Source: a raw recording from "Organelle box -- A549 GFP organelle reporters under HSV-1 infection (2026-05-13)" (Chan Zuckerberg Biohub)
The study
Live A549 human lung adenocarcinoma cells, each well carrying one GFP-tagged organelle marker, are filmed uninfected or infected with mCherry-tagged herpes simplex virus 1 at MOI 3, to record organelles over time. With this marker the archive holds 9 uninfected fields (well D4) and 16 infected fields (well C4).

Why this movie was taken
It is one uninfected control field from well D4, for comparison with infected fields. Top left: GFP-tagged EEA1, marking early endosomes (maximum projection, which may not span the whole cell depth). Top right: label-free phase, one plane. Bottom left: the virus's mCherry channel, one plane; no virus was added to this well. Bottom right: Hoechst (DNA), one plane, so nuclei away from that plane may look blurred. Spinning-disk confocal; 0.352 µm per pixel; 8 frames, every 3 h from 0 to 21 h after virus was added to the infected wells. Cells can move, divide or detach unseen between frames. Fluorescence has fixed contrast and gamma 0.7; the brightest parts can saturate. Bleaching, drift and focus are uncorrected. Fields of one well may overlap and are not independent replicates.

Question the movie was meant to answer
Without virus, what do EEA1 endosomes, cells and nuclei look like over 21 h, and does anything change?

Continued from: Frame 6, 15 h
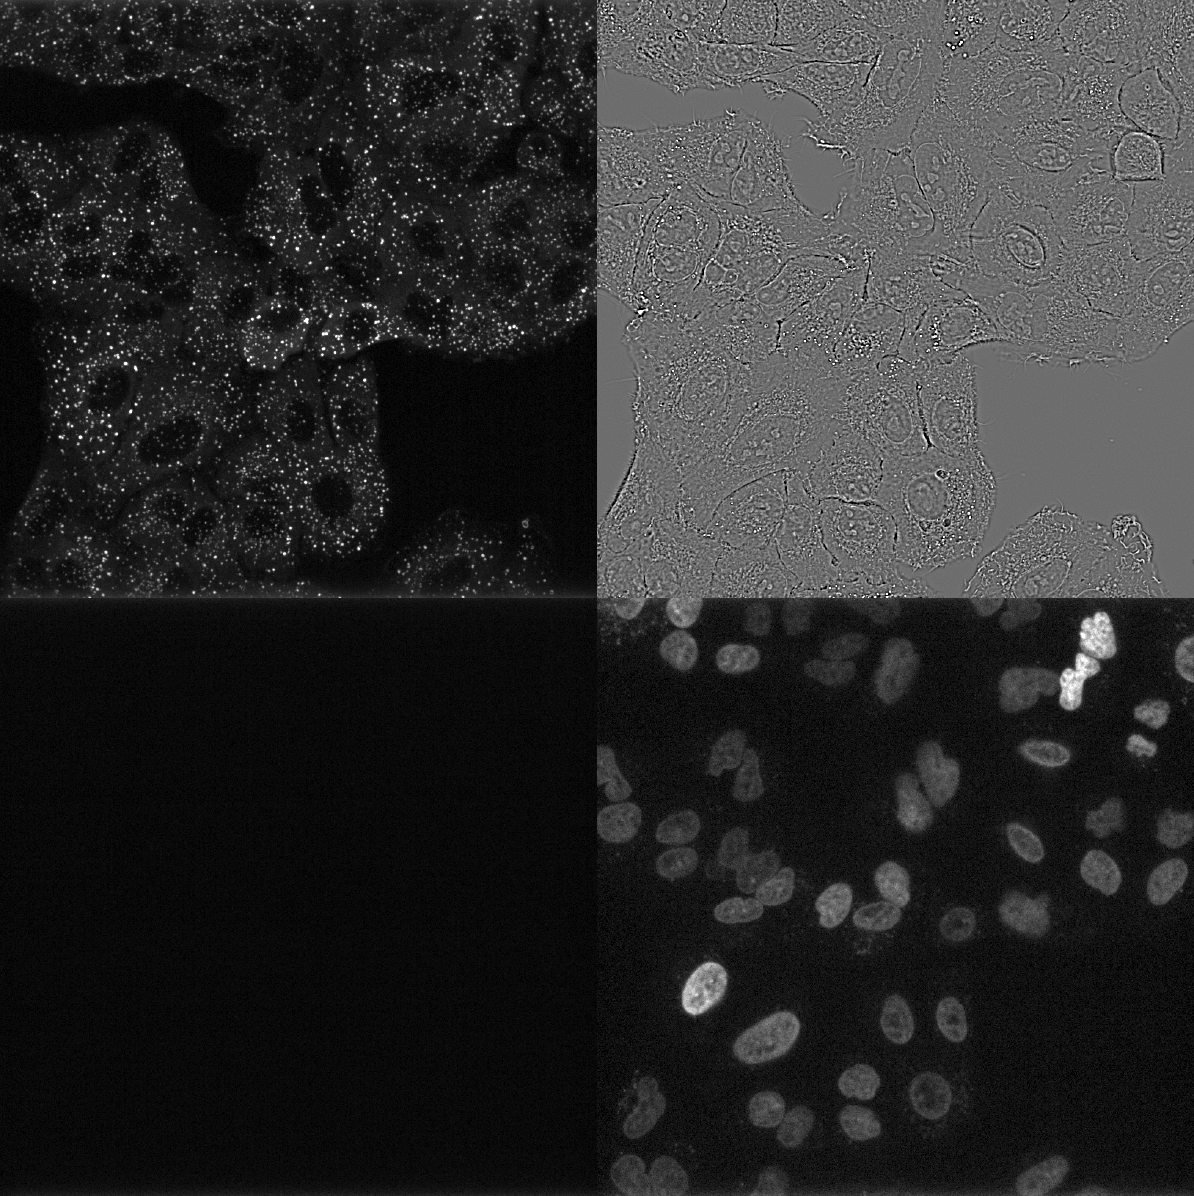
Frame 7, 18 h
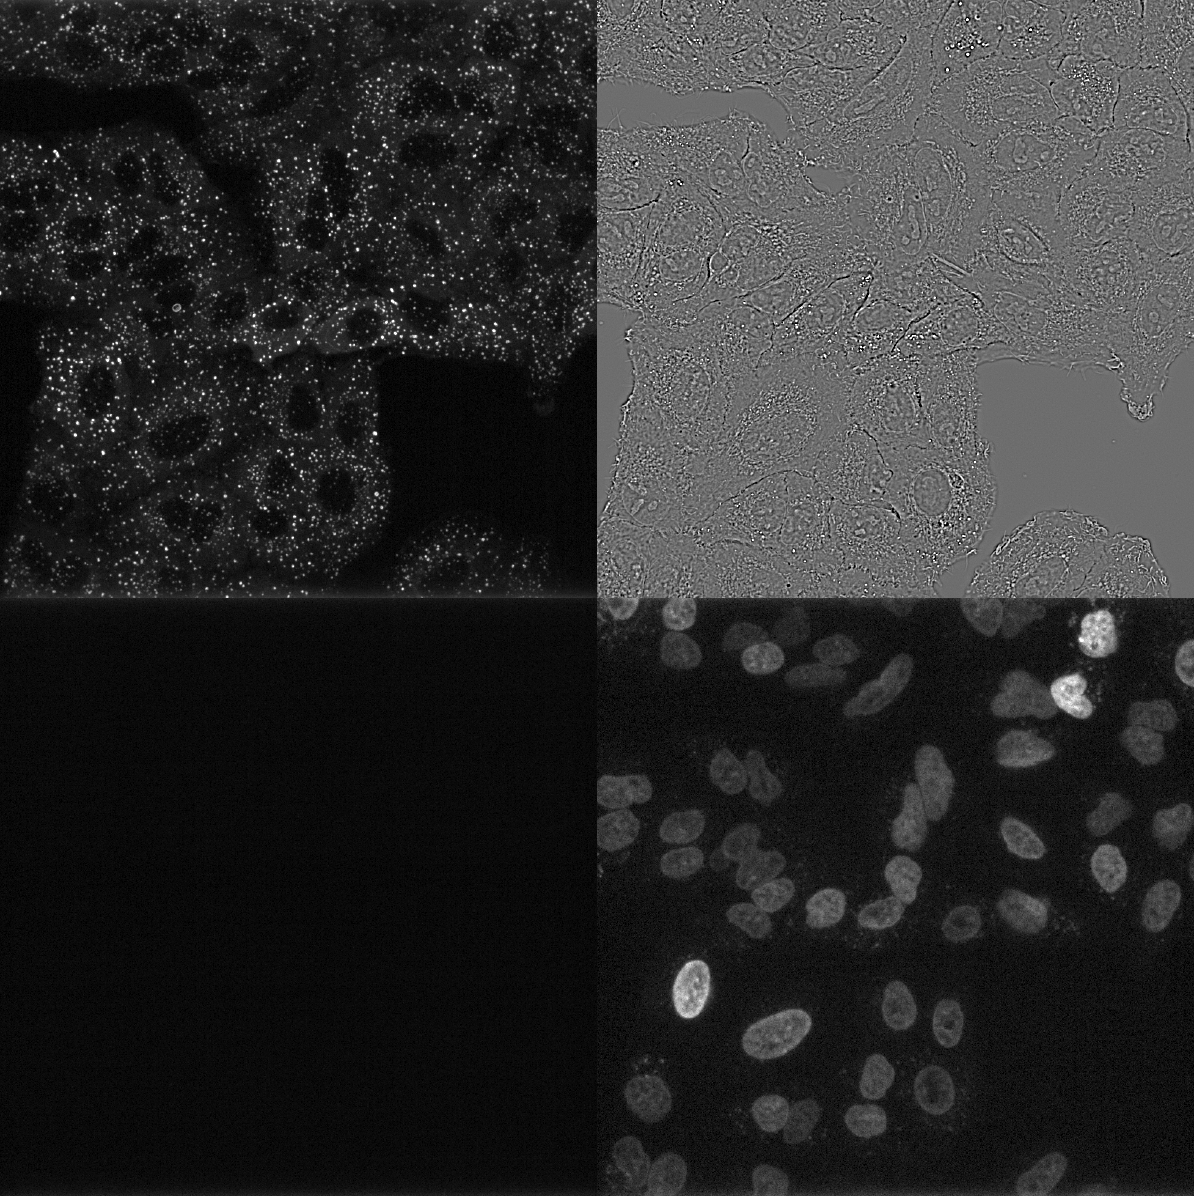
The uninfected cells have moved from a burst of division into recovery and spreading, with no condensed mitotic figure now evident. The compact chromatin pair has become two broader, paler nuclei in flattened daughters, confirming late telophase. The bright dumbbell-shaped nucleus is now compact and notched, and its sister is rounder. Their lobing was therefore partly transient, as expected while reassembled envelopes expand, though the remaining notch may persist.

Cells bordering the inner part of the cleft between the islands have spread across most of it, leaving a small hole; its outer end is still open. The new sheet contains very little EEA1 signal, probably because it is thin lamella, into which endosomes have not yet moved. A nearby nucleus has become long and creased, probably as its cell stretches. At the right edge, another cell extends an EEA1-containing protrusion with a ruffled tip into open space, while the ruffle at lower right has flattened.

Endosomes stay numerous and dispersed. One EEA1-rimmed ring lies within the sheet, away from any ruffle, so it could be a macropinosome that has moved inward or a swollen endosome; either way, such rings also arise without virus. mCherry stays dark.

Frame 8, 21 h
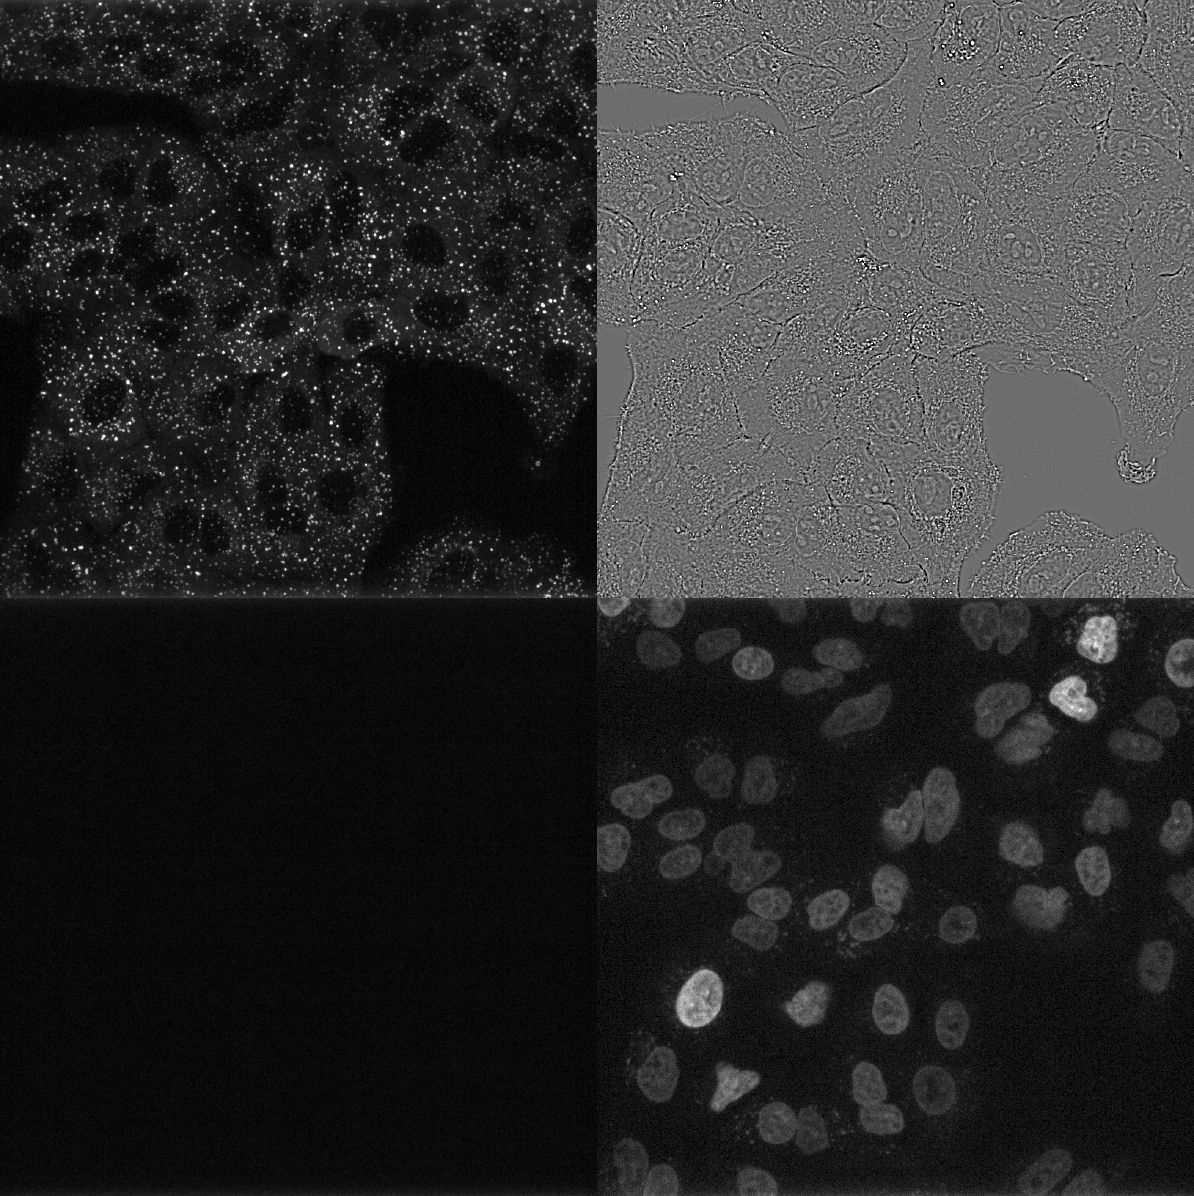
The uninfected cells are still dividing while the sheet closes. In the lower island, two smaller, angular nuclei lie in separate cells where one large interphase nucleus sat at 18 h, so that cell probably completed mitosis unseen. One likely daughter holds fine, dim EEA1 puncta, while the other resembles the cell before division. Neighbours vary just as widely, so this pair does not show a clear endosome change after mitosis.

The small hole in the cleft between the islands has sealed, although the outer end of the cleft is still open. Much of the new lamella remains poor in EEA1, so endosomes populate it more slowly than the edge advances. At the right edge, the protruding cell's ruffled tip has advanced roughly 22 µm and its nucleus has followed by a similar distance, indicating whole-cell migration. A small EEA1-rimmed ring sits in that ruffle, probably another macropinosome.

One elongated nucleus has rounded while another has become creased, but the bright notched nucleus persists. With mCherry still dark, the control shows that division, EEA1-rimmed vacuoles, irregular nuclei and cell-to-cell differences in EEA1 puncta all occur without virus, while most cells keep dispersed puncta through 21 h.

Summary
These uninfected A549 cells kept a dispersed early-endosome system while they migrated, divided and closed gaps. From other work, EEA1 tethers incoming vesicles to Rab5- and PI3P-bearing membranes, which sort cargo for recycling or degradation. At 0 h almost every cell held scattered EEA1 puncta, and two held EEA1-rimmed vacuoles. By 3 h one cell had sent an EEA1-filled arm about 65 µm across open space, which had largely retracted at 6 h.

Division was evident from 6 h, with a telophase pair; several cells divided unseen by 9 h, and three were in mitosis at 12 h, all divided by 15 h. Visible nuclei rose from about 30 to nearly 60 over the movie, partly through cells moving into the field. Some dividing cells had finer or fewer EEA1 puncta and others did not. By 21 h cells had sealed the inner part of the cleft between the islands, and one at the right edge had migrated outward.

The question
The movie answers this partly. Without virus, EEA1 endosomes remain numerous, separate and dispersed from 0 to 21 h, at a steady 9 to 10 puncta per 100 µm² of cell, with no field-wide clustering or loss. The brightest puncta become about a quarter less frequent over the first 6 h and then level off. Three other uninfected fields of the same well dim in the same way, so this is a baseline change; settling of the cells, bleaching or focus could cause it.

The cells do change: they divide, migrate and form a more continuous sheet. Most nuclei are interphase, but lobed ones occur throughout, and some reshape after division (15 to 21 h). mCherry stays dark. One field sampled every 3 h cannot show how typical the single-cell events are, or their rates.

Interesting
1. Early endosomes may be remodelled in some mitoses: puncta were finer or fewer in the telophase pair (6 h), a rounded cell (9 h) and the cell with the H-shaped figure (12 h), but stayed bright in another rounded cell (12 h). Recovery was partial in the telophase daughters and absent at 15 h in those of the H-shaped figure. My confidence is low to moderate, because rounded cells may exceed the projected depth. Minute-scale 3D imaging with a PI3P probe and a second endosome marker would test this.

2. A nucleus with strong Hoechst signal and about twice the median area in the upper right (3 to 9 h) probably gave rise to the cell in mitosis at 12 h and its bright, lobed daughters at 15 h, one still notched at 21 h. This could mean a near-polyploid cell segregating chromosomes imperfectly. My confidence is low to moderate, because dye uptake varies and Hoechst can itself damage DNA. Lineage tracking with labelled histone, DNA-content measurement and a dye-free control would test it.

3. EEA1-rimmed rings lay in or just behind membrane ruffles (0, 15 and 21 h), so ruffling edges probably form macropinosomes that acquire EEA1, as in other cells [PMC4179697]. I am moderately sure; a fluid-phase dye would test it. Swollen rings in infected fields should be judged against this.

4. New lamella in the closed cleft stays poor in EEA1 (18 to 21 h), so endosomes may enter thin cytoplasm slowly. I am moderately sure of the sparsity. Volumetric imaging with a membrane label, with and without microtubule disruption, would test thickness against transport.

